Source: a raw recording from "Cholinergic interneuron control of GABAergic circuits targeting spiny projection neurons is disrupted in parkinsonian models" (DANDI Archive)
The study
The authors examine how striatal cholinergic interneurons act, through acetylcholine, on GABAergic circuits that target spiny projection neurons, comparing control mice with mouse models of Parkinson's disease.

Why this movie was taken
It is one of many repeated trials, in control and model mice, that image electrically evoked acetylcholine release. This is a male C57BL/6 Parkinson's model mouse (keyword: dopamine depletion; mouse 1, slice 4, field 2, trial 2); live 280 µm sagittal slice, striatum. GRAB-ACh3.0, a membrane sensor, brightens when it binds extracellular acetylcholine (two-photon, 920 nm). Left: fluorescence, fixed contrast. Right: dF/F against the 3 s before the pulse, from -20% (black) to +150% (white). The field is a disc 50 µm across, 0.13 µm per pixel; black corners and central dot are unscanned. The clip has 240 frames over 0 to 12.28 s, about 0.05 s apart. One electrical pulse is logged at 4.95 s, from a bipolar electrode outside the field. Frames are smoothed over three time points and in space, so timing and fine detail are slightly blurred; fine flicker is photon noise. Motion and bleaching are uncorrected. Any drug applied is not given here. No structures are labelled.

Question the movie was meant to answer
Does the acetylcholine signal change around a single electrical pulse in this field, and if so when, where, by how much and for how long?

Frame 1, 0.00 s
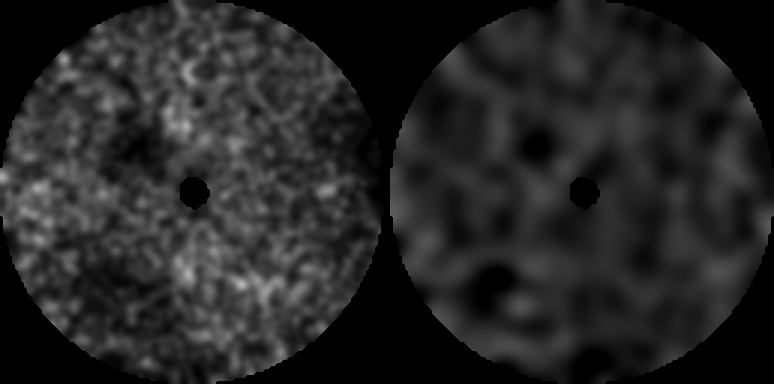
The striatal neuropil here is resting, with no sign yet of evoked acetylcholine release. The dF/F signal stays close to baseline across the field, and its few deeper dips lie mostly over dim tissue, where photon noise distorts the ratio most. This does not show that acetylcholine is absent, because any steady tone is already part of the baseline.

The GRAB-ACh3.0 sensor sits in cell membranes and gives the fine mottled fluorescence, probably from densely packed dendrites, axons and other processes. Dimmer areas carry little sensor membrane. One, about 8 to 9 µm across, fits a spiny neuron's cell body. A larger, sharply bordered area near 20 µm wide is more likely a fibre bundle, or possibly a large or clustered soma. A third lies at the field's edge.

In striatum generally, cholinergic interneurons are sparse but their axons branch very densely. Many fire spontaneously in slices, and acetylcholinesterase quickly breaks down what they release. Acetylcholine acts on nicotinic receptors on GABAergic interneurons and dopamine axons, and on muscarinic receptors on many cells, including the cholinergic terminals, where it restrains further release. Dopamine acting through D2 receptors normally restrains these interneurons, so depletion should lift a brake; yet in lesioned mice they also fire more slowly by themselves (PMC7380940), so the net effect on release cannot be assumed.

The pulse at 4.95 s should excite local axons, testing how much acetylcholine they release, how widely it spreads and how fast it clears.

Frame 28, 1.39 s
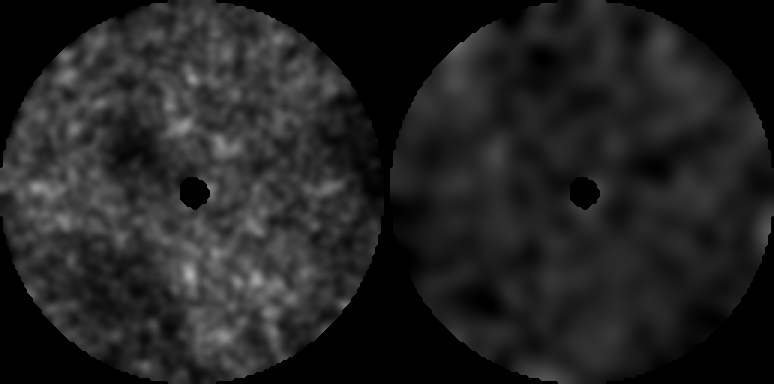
The striatal neuropil stays at rest, with no acetylcholine transient visible over these 1.4 s. Small patches of dF/F rise and fade between neighbouring frames without recurring in one place or spreading, as expected of photon noise. The field grows about 2% dimmer than at the start, but a drift that small could be bleaching as easily as falling acetylcholine.

This quiet does not mean the cholinergic interneurons are silent. If they fire tonically, as they often do in slices, release from many overlapping axons would probably merge into a steady tone, because each binding event outlasts the release that caused it and esterase limits each release event. The dim presumed soma and the large sensor-poor area keep their places, so the same tissue is being sampled.

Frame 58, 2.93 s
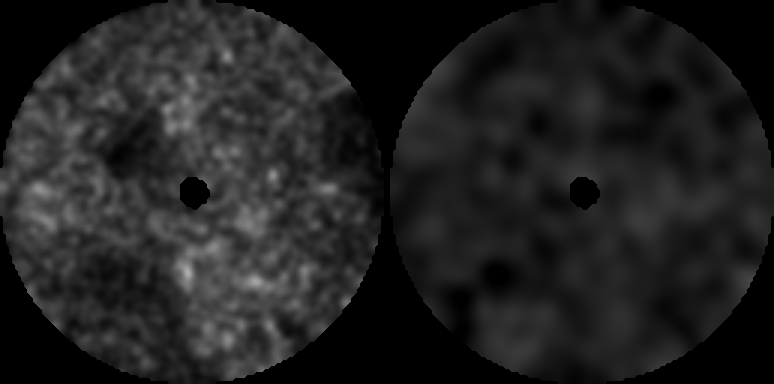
The striatal neuropil is still at rest, and no spontaneous acetylcholine event appears in the 1.5 s up to 2.93 s. dF/F patches come and go between neighbouring moments without growing, spreading or returning to the same place, so they are no more than photon noise. If the cholinergic interneurons feeding this field are firing, their axons are probably not releasing together strongly enough to lift acetylcholine above the tonic level. A small burst or pause in one axon could still be lost in this noise.

The field does dim a little, by about 2 to 3%, most of it near 2.7 s. Continued bleaching or a small laser change would explain this, and a slight fall in tone cannot be excluded. The dim, presumed somatic or fibre-rich areas, including one at the field's edge, hold their position and shape, so the same membrane is being sampled and the slice is not visibly swelling or drifting. From about 1.95 s these frames also belong to the reference period, so their average lies near zero by construction; what is informative is the absence of any transient within it.

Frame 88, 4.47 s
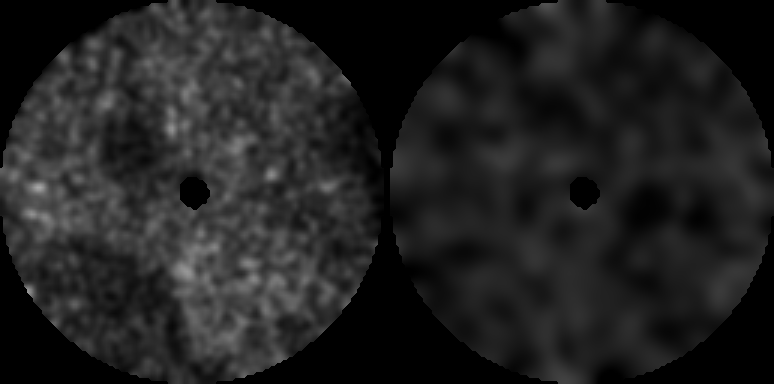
The striatal neuropil remains at rest up to 4.47 s, about half a second before the pulse, with no spontaneous acetylcholine transient or drift visible. The dF/F patches still change place from one moment to the next, including over the large dim area where little sensor membrane makes the ratio least reliable, so none marks a release site.

The steadiness matters for what follows. With no recent burst of release to clear or recover from, the cholinergic terminals probably meet the pulse with their vesicle supply and muscarinic autoinhibition set only by ongoing tonic activity. How strong that tone is in this dopamine-depleted slice cannot be read here, because dF/F removes any constant level of bound sensor. A field-wide rise locked to 4.95 s that clearly exceeded this flicker would therefore be hard to attribute to spontaneous release, whereas a small or very local response could be missed in a single trial.

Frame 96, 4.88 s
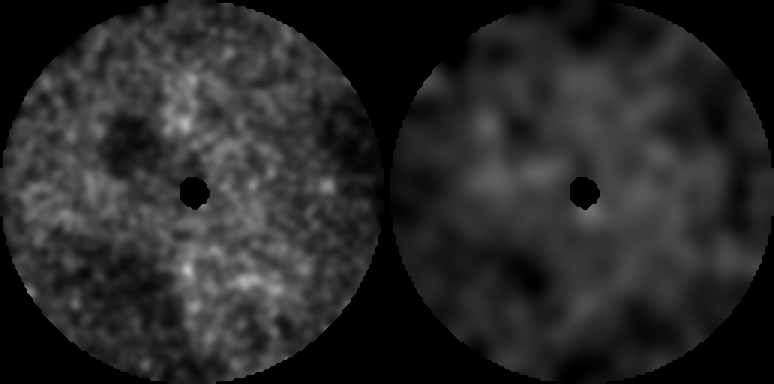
The neuropil now shows its first broad rise in acetylcholine-bound sensor, probably the leading edge of the evoked release. Up to 4.83 s the dF/F patches only flickered, but at 4.88 s most of the central field lifts together, to roughly 15-25% above baseline, while the rim and the large sensor-poor area stay near zero. That coherence goes beyond the earlier noise.

The rise cannot truly precede its cause at 4.95 s. Each frame is blended with its neighbours, so signal from the next scan, probably under way when the pulse fired, would leak back into this one. Spontaneous release just before the pulse is possible but less likely. The central bias may likewise reflect the order in which the disc is scanned rather than release starting there.

If this is the evoked response, many cholinergic axons are probably releasing nearly together, and their acetylcholine is reaching sensor across tens of micrometres of neuropil. Onset time and full size cannot be judged yet.

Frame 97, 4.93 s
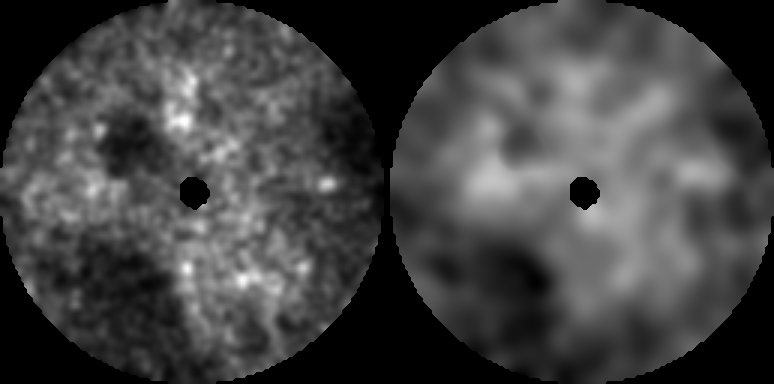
The evoked acetylcholine release is now unmistakable, with sensor binding climbing steeply across the neuropil in a single 0.05 s step. Most of the central field goes from about 15-25% to roughly 55-75% above baseline, and a few patches, notably beside the presumed soma, pass 100%. Temporal blending still explains why the rise appears around the logged pulse rather than after it, and a jump this large makes spontaneous release less likely.

The pulse has probably driven near-synchronous spikes in many cholinergic axons, so vesicles release faster than esterase can clear the transmitter. The sensor's own binding probably slows the visible rise.

The large sensor-poor area gains almost no raw fluorescence while the neuropil gains strongly. Stray light from the pulse would add to both alike, so this pattern supports real binding on neuropil membranes. The presumed soma lags its surroundings, though its dF/F is noisy and damped because it is dim. The brightest patches may lie near release-rich axons, but noise could contribute. The weaker rim may still reflect scan order.

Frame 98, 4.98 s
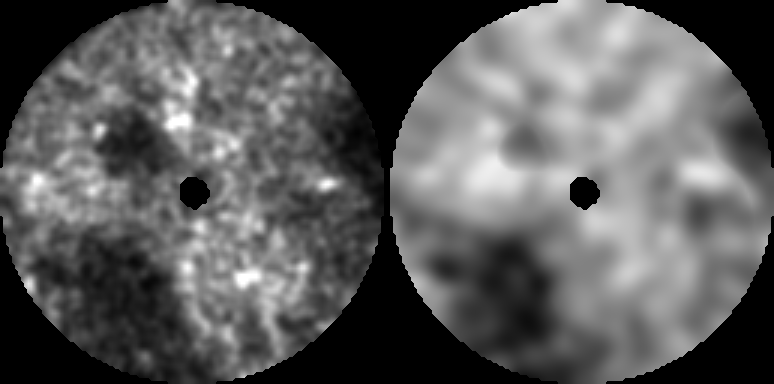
The released acetylcholine now occupies sensor throughout the neuropil, including the rim that lagged before. Most of it reads about 65-95% above baseline at 4.98 s, and the brightest patch, beside the presumed soma, reaches roughly 125-140%. The rim gains most in this step, evening out the earlier central bias. That supports scan order over outward spread from the centre, although diffusion cannot be excluded.

Such uniform filling suggests densely overlapping cholinergic axons that released almost together, so no point in the neuropil lies far from a source. Patches already bright at 4.93 s stay brightest, so they are unlikely to be pure noise; probably they combine more release nearby with more functional sensor. The presumed soma reads only about 50-60% in dF/F, but that ratio is damped over dim tissue; its raw fluorescence rises by about three quarters, nearly in proportion to its surroundings, so it holds less sensor rather than clearly seeing less acetylcholine. The large sensor-poor area rises only about 10-15%, again arguing against a stray-light artefact. Binding is still outpacing clearance, so the peak is not yet established.

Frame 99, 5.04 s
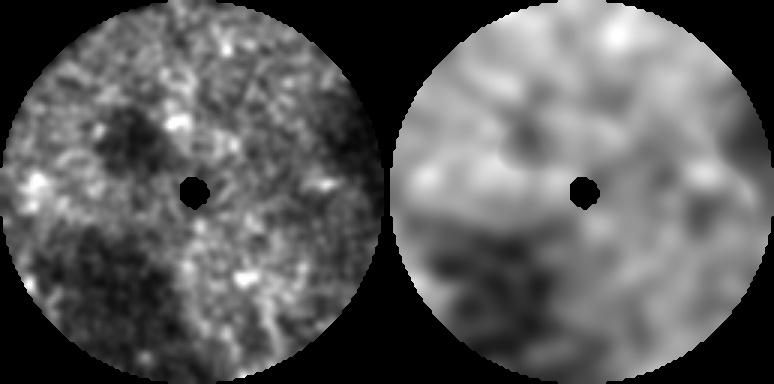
The evoked acetylcholine signal has stopped climbing and is at or near its peak, within about 0.1 s of the logged pulse. Most neuropil still reads roughly 65-95% above baseline, but the steep earlier gain is gone. Tissue around the centre has slipped by about 10 points, while the rim has risen by as much, with one patch at the upper rim reaching about 150%. These opposite shifts exceed the noise of such broad areas; most likely the centre is sampled later in each scan, so it shows both rise and decay sooner than the rim.

The terminals have probably finished most of their synchronous release, and esterase is probably already removing free acetylcholine. The sensor must unbind its transmitter before it dims, so this plateau need not mean continuing release. Muscarinic autoinhibition is probably too slow to have ended so brief a burst.

The bright neuropil beside the presumed soma persists, supporting a stable local difference in release or sensor membrane. The soma's low dF/F persists too, but mostly reflects damping over dim tissue.

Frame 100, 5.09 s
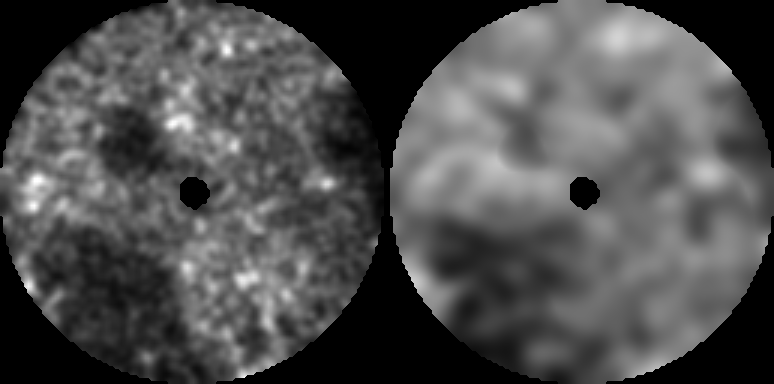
Acetylcholine clearance now outpaces release, and sensor occupancy falls across the whole responding neuropil. Most of it drops from about 65-95% to roughly 50-75% above baseline in 0.05 s, with the raw fluorescence dimming too, so the peak lay near 4.98-5.04 s. The rim, still rising a moment ago, now falls as well, and centre and rim read nearly alike.

The cholinergic terminals have probably stopped synchronous release, leaving esterase to break down what remains. Free acetylcholine has probably fallen further than the signal shows, because bound sensor must first let go. Decline almost everywhere at once fits local breakdown around dense axons better than a wave diffusing away from one source.

Neuropil bordering the presumed soma and a patch near the upper rim remain relatively bright, so their stronger responses persist into decay. The large sensor-poor area stays nearer baseline, at about 20%.

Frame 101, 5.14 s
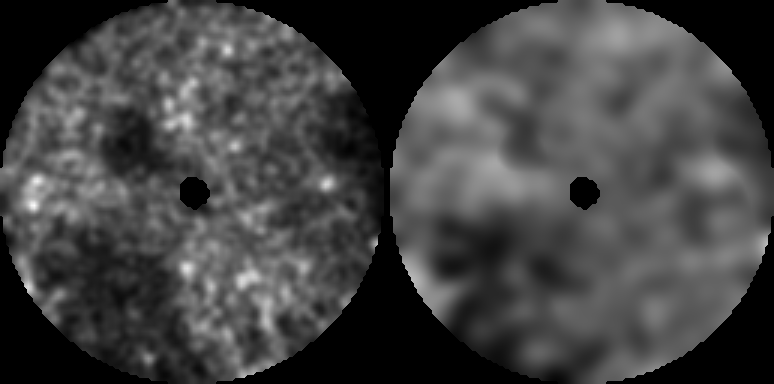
Acetylcholine keeps clearing throughout the neuropil, and the fall has barely slowed. Most membranes drop from about 50-75% to roughly 35-55% above baseline in this 0.05 s step, so close to half the peak response has gone within about 0.1 s of the plateau. Terminals are therefore probably adding little new transmitter, and esterase is probably keeping free acetylcholine low enough that little rebinds.

Occupancy can fall no faster than the sensor unbinds, so the sensor itself must release acetylcholine at least this quickly here, and the visible decay is an upper limit on how long free transmitter lasted.

The upper rim patch falls from about 110% to near 80%, in proportion to its surroundings, so its larger response is not just a noisy peak. Neuropil beside the presumed soma and a patch toward the opposite edge stay near 75%, fitting larger initial responses or slower local clearance; one trial cannot separate these. The large sensor-poor area holds a small rise of nearly 20%, possibly from sparse membranes or light from neighbouring neuropil.

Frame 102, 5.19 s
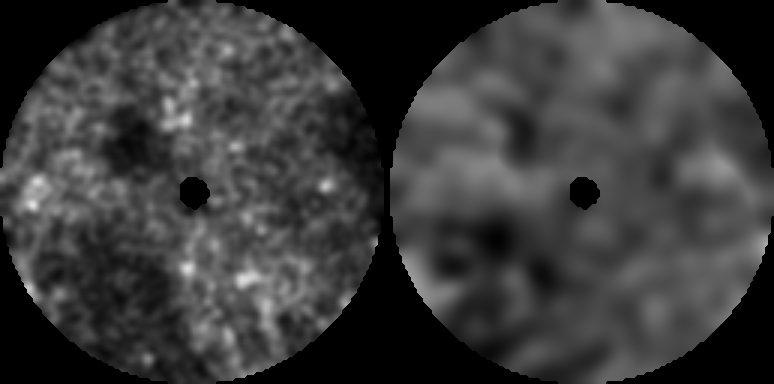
Acetylcholine continues to leave the sensor across the neuropil, but each step now removes less. Most membranes go from about 35-55% to roughly 25-40% above baseline, around 13 points lost against about 17 in the step before. The proportional loss is nearly constant, at just over a quarter per step, as expected if bound sensor is emptying roughly exponentially, with a time constant between 0.15 and 0.2 s. Esterase has probably already removed most of the evoked free transmitter, so unbinding may now set the pace, although slow clearance or weak residual release would look similar. In other striatal slices an esterase inhibitor prolongs this sensor's response to a single pulse (PMC13449880), so clearance clearly can control the decay.

No second rise appears, so any rebound firing or recruited release is too weak to show here. The presumed soma approaches baseline, which need not mean faster clearance there, because its dim signal is noisy. Neuropil beside it and the patch toward the opposite edge fall too but stay near 55-60%, so their larger responses still persist.

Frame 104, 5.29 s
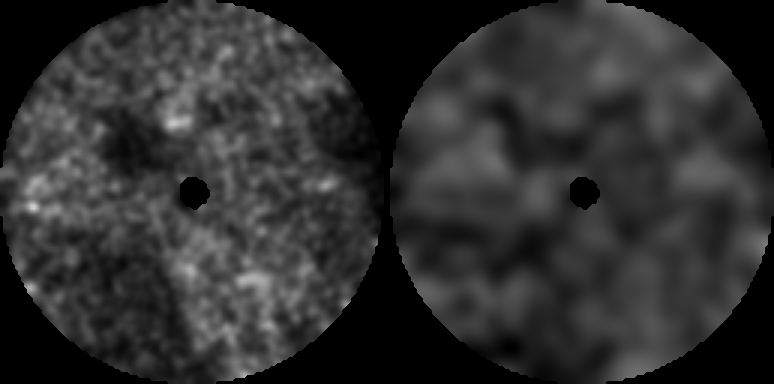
The evoked acetylcholine signal is emptying into its tail, with nearly half of what remained at 5.19 s gone in 0.1 s. Most neuropil falls from roughly 25-40% to about 10-25% above baseline, passing through intermediate values at 5.24 s. That keeps the time constant between 0.15 and 0.2 s, so decay still looks close to a single exponential. Lingering release or saturated esterase would probably have flattened it by now, though a small slow component could be hidden.

Nicotinic receptors on nearby GABAergic interneurons have probably seen an even briefer pulse, since the sensor's unbinding prolongs the signal.

Neuropil beside the presumed soma and the patch toward the opposite edge fall to about 40%, roughly in step with their surroundings. This favours larger initial responses there over slower local clearance. Much of the field is now close to resting flicker, but its shared positive offset shows recovery is incomplete. No pause-like dip below baseline can be judged yet.

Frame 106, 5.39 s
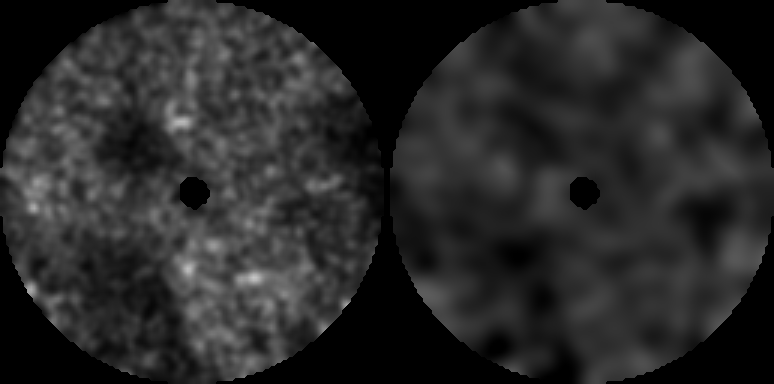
The neuropil has nearly finished clearing the evoked acetylcholine, with sensor occupancy approaching its resting level within about 0.45 s of the pulse. Most membranes slip from roughly 10-25% to about 5-15% above baseline, and raw fluorescence dims slightly as well. The loss per step is now small, as expected late in a near-exponential decay with a time constant near 0.18 s, though flicker is too large to exclude a slightly slower tail.

Esterase has probably already removed almost all the evoked free transmitter, leaving the last bound sensor to unbind. No renewed rise is visible, so any later release is below detection here.

The two stronger-responding areas, beside the presumed soma and toward the opposite edge, fall to about 15-30% and no longer stand out clearly, further evidence against trapped transmitter or persistent local release. Small areas near or below baseline, including a new one near the edge, are no larger than earlier noise, so they do not show a cholinergic pause.

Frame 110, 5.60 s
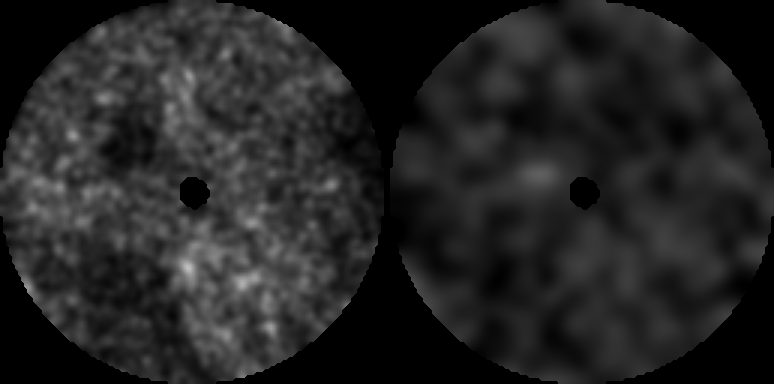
The neuropil has returned almost to its resting acetylcholine level, about 0.65 s after the pulse. Most membranes slip from roughly 5-15% above baseline to about 0-10%, with no clear step on the way, and ordinary flicker now accounts for most of the pattern. A 0.18 s time constant predicts about 3% left by now, which is what the field averages, so this supports one brief release followed by clearance and sensor unbinding, without a large slow component.

One small patch bordering the presumed soma brightens at 5.55 s and reaches perhaps 40% at 5.60 s. Temporal blending can stretch one noisy scan across neighbouring frames, so this is not yet evidence of local release.

The field as a whole has not dropped below baseline. A cholinergic pause after the evoked spike is therefore absent or too small to see, although residual bound sensor could still mask a modest fall in tone.

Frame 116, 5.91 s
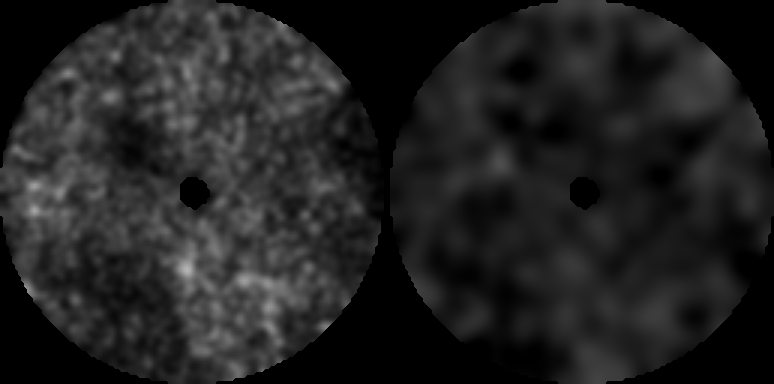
The neuropil is back at its resting acetylcholine level by 5.91 s, just under 1 s after the pulse. The small shared offset at 5.60 s fades over the next 0.1 to 0.2 s, and dF/F then only flickers around zero, so no slow component of release or clearance is visible. With the terminals quiet beyond their usual tone, binding and unbinding at the sensor have probably regained their pre-pulse balance.

The patch bordering the presumed soma has largely gone by 5.65 s, and another nearby brightens only at 5.86-5.91 s. Neither spreads, and blending can prolong one noisy scan, so noise explains both better than local release.

Little evoked binding should now remain to mask a fall in tone, yet the field does not settle clearly below baseline. Any cholinergic pause is therefore absent, too shallow or brief to detect here, or hidden because tonic release contributes little to the baseline.

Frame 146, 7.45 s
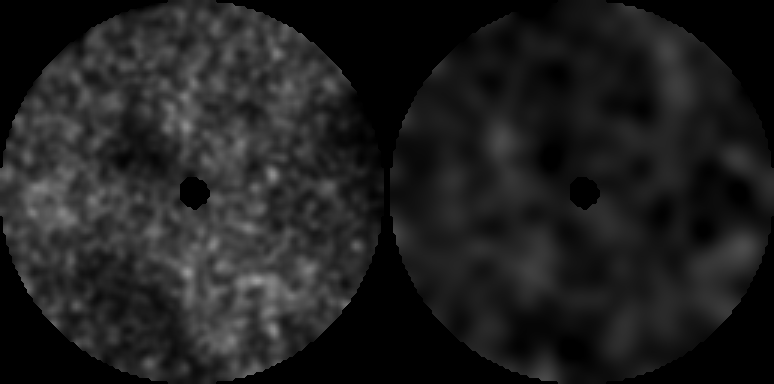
The neuropil stays at its resting acetylcholine level from 5.91 to 7.45 s, leaving the single evoked transient as the only clear response so far. dF/F hovers near zero without a shared rise, so no delayed or rebound release appears in the moments sampled, though a brief event between them could be missed.

The field does not fall clearly below baseline either. It may be slightly dimmer by the end, but bleaching could account for that. Pauses in cholinergic firing described in other work usually last from a few hundred milliseconds to about a second, so most of that window has passed without a visible dip; this does not prove that the interneurons kept firing.

A patch beside the presumed soma is bright again at 7.45 s, close to where one appeared at 5.91 s. It was not sustained in between and is flicker-sized, so noise over dim tissue remains likelier than a local release site. The soma and large sensor-poor area hold their positions, arguing against slice movement masking a change.

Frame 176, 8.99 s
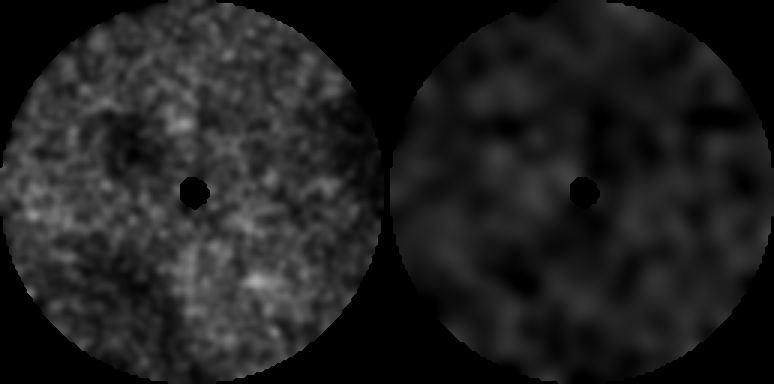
The neuropil stays at its resting acetylcholine level up to 8.99 s, about 4 s after the pulse, with no delayed release and no clear sustained dip. dF/F still flickers around zero or about 2 to 3% below, a shift small enough to be bleaching. The patch beside the presumed soma at 7.45 s is gone by 7.71 s, and later ones near the centre also change place, supporting noise over a local release site.

One small spot in the neuropil opposite the large sensor-poor area stands out in raw fluorescence, but it was already there before the pulse. At the pulse it gained about as much fluorescence as ordinary neuropil, only some 40% of its own higher baseline. Its extra brightness is therefore probably unresponsive material, such as autofluorescence or sensor held inside a cell, and not persistent release.

The pulse therefore seems to have left no lasting change in acetylcholine tone. Whether the terminals have also recovered their vesicle supply and release probability cannot be known without a second pulse.

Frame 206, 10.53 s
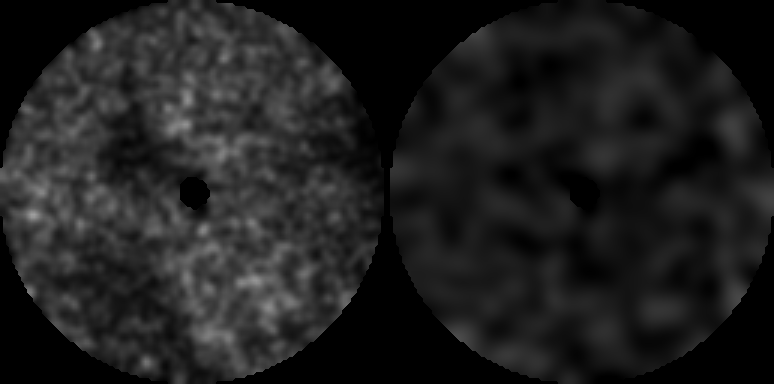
The neuropil stays at its resting acetylcholine level up to 10.53 s, more than 5.5 s after the pulse, with no delayed release and no abrupt dip. dF/F averages about 4 to 6% below baseline, and its patches keep changing place. Gradual bleaching explains this deficit more simply than a fall in tonic release: the field had already lost about 5% before the pulse was given, and a cholinergic pause should begin and end within about a second rather than persist. A single trial without bleaching correction cannot rule out a small loss of tone.

The presumed soma and the large sensor-poor area remain in place, so the same tissue is still being sampled. The small fixed bright spot flickers from one moment to the next around an unchanged average, as photon noise would make it.

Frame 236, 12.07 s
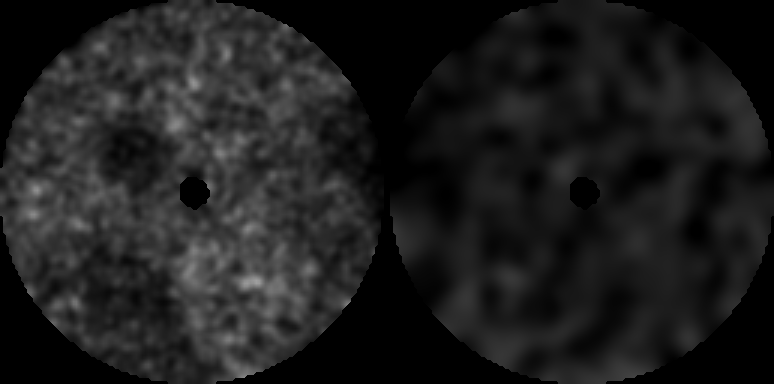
The neuropil stays at its resting acetylcholine level to 12.07 s, more than 7 s after the pulse, with no delayed release or pause-like dip. dF/F remains about 5% below baseline, with only shifting flicker and no further clear decline, so gradual bleaching is still the simpler explanation, though a small loss of tone is possible.

This trial therefore shows one field-wide response at the pulse, with most neuropil peaking near 65-95% within about 0.1 s, decaying with a time constant near 0.18 s and over within 1 s. Terminals across the field probably spent one synchronous burst of vesicles and then fell back to their resting behaviour, with no sign of rebound firing strong enough to see. Dopamine-depleted cholinergic axons here can still release strongly and briefly; whether depletion altered that release needs control slices.

